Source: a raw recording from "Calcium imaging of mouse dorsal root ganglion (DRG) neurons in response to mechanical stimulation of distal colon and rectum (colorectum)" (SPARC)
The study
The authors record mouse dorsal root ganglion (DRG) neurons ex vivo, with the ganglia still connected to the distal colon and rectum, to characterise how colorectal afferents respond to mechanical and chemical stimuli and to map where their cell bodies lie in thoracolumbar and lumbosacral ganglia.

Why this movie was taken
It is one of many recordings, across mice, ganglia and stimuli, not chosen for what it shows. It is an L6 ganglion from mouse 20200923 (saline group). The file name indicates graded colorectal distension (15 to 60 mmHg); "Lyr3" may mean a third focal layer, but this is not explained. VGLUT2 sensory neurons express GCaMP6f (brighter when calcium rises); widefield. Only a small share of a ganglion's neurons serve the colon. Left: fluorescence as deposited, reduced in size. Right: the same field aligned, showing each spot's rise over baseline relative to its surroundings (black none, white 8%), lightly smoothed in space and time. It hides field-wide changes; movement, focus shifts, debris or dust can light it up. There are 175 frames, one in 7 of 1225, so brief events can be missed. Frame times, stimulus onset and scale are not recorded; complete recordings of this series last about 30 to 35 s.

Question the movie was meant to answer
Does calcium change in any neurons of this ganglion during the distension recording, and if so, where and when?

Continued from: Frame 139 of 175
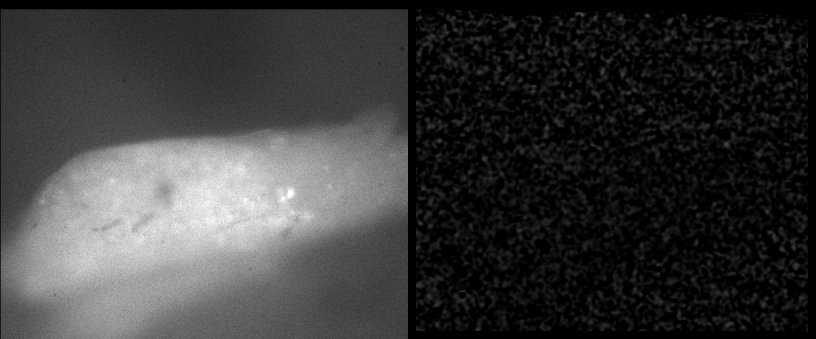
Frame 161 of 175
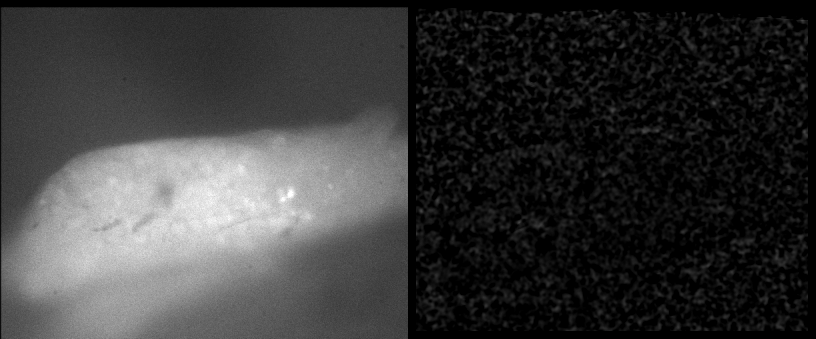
The L6 neurons stay silent for probably about four seconds, the longest quiet spell since the first bout. No VGLUT2 soma shows a compact, growing calcium rise, including the rod pair, the blunt-side soma, the soma below the rods and the neuron beside the dark patch. The rods and bright cluster remain resolved, so gross defocus does not explain this.

The ganglion stays almost still near its resting position and makes no fifth jump. The silence is therefore what an ended stimulus should leave: with the gut slack, mechanically gated channels close and the afferents stop firing. The absence of a fifth bout at the previous spacing fits a fixed series of four distension steps and argues against a spontaneous, self-repeating drive. It also shows that the responding cells have little ongoing discharge in this layer once the stretch is gone. Adaptation need not be invoked here, because no stretch appears to be applied.

The upper margin keeps a faint, fluctuating haze, so the tissue still moves slightly with no soma responding. Movement this small therefore does not by itself produce soma-like signals, although the larger shifts are not tested here.

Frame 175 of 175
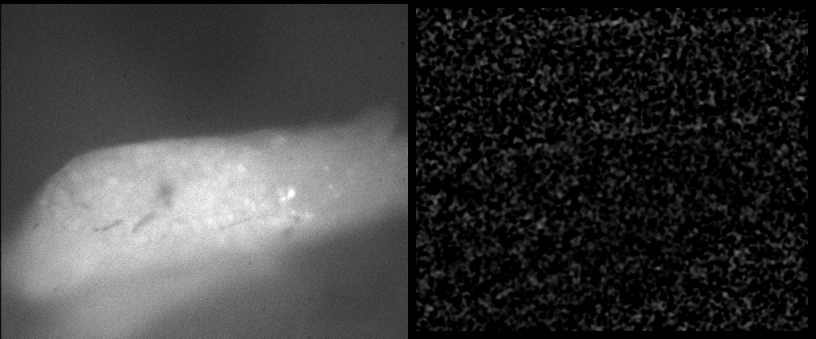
The L6 neurons stay silent to the end of the recording, another two to three seconds or so, and none of the earlier responders regains a compact calcium rise. The margin and rod edges briefly light up as the tissue settles slightly further back, somewhat more than in the previous quiet spell, yet no rounded spot accompanies them. This again suggests that modest movement alone does not mimic a responding soma. The graininess strengthens in the last frame, but it does so outside the ganglion too, so it is noise, probably from less temporal smoothing at the end of the recording.

Calcium therefore changed in a small set of neurons, mainly in the broader half of the ganglion, in four bouts with differing membership and timing, while the bright cluster never clearly responded. Each bout began within about a second of a step-like displacement of the ganglion, and neurons that were still raised faded after it moved back, so graded colorectal stretch with adaptation is the likeliest account. The final silence most probably reflects a relaxed gut. Without a pressure trace the steps cannot be given exact pressures, and tugging on the nerve during each step is not fully excluded.

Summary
Colorectal afferents turn gut-wall stretch into spikes. Those spikes open calcium channels in their DRG somata, and GCaMP6f reports the entry. The times here assume a 30 to 35 s recording. The ganglion itself marks the stimulus: it is pulled into four held displacements, each larger than the last and lasting about 4 to 5 s, with gaps of about 1.5 s. The same jumps occur at the same moments in two other layers of this ganglion, so they almost certainly are the four distension steps (15, 30, 45 and 60 mmHg for 5 s each in earlier work with this kind of preparation [PMC6513768]). The L6 neurons were quiet until the first step, then several somata in the broader half loaded calcium within a second. A neuron beside the dark patch joined about 2 s later and stayed high through the gap and the second step. The rod pair fell silent between steps and fired again with the second. The third and fourth steps engaged fewer cells, led by the lower rod cell and a blunt-side soma that had responded weakly from the start. After the last release, no soma responded again. The bright cluster toward the tapering end never clearly responded.

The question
Yes, calcium changed: seven somata rose convincingly, with two weaker ones (below the dark patch and beside the soma below the rods), all in the broader half of the ganglion. Rises began at frames 9 to 10, 41, 74 to 75 and 106 to 107, one or two frames after each displacement began or, in the first step, as it was completed. Releases came near frames 32, 65, 97 and 130, and calcium still raised then faded within about one to two seconds in most cells. Raw local rises reached about 5 to 12%. Rounded spots with separate time courses, while the ganglion held still, support real calcium, whereas the margin, rod edges and the smudge over the patch follow the displacement and are movement. The movie therefore answers where and when clearly for this layer. If the first step was 15 mmHg, the first responders are low-threshold afferents, but no pressure trace confirms that, and nerve tugging during the steps is not fully excluded.

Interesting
1. Most responses shrank as the displacement grew. The upper soma rose nearly 10% in the first step, about half that in the second and not at all afterwards, whereas the blunt-side soma was as strong or stronger in the last two. Adaptation across closely spaced steps is likely, but the rods also lost about a third of their contrast in the largest step, so defocus contributes. Confidence is moderate. Repeat the series in descending or random order with longer gaps, and refocus during each step.

2. The patch neuron started about 2 s into a constant stretch, outlasted two releases, and largely failed in the last step. It may have slow, after-discharging firing, or be driven by something other than wall stretch. It cleared promptly after the third step, so slow clearance alone is unlikely. Confidence is moderate that it differs, low about the cause. Compare held pressure steps with brief nerve stimulation, and retrogradely label colonic neurons.

3. The two neighbouring rod neurons started together in the first three steps, though they recovered out of step and the upper one weakened. The shared step explains joint onset, so it is not evidence of coupling. Coupling between satellite glia around colonic neurons increases with colonic inflammation [PMC4602093], but this mouse was in the saline group. Confidence in any coupling is low. Probe the colon locally to map their receptive fields, and test gap-junction blockers.

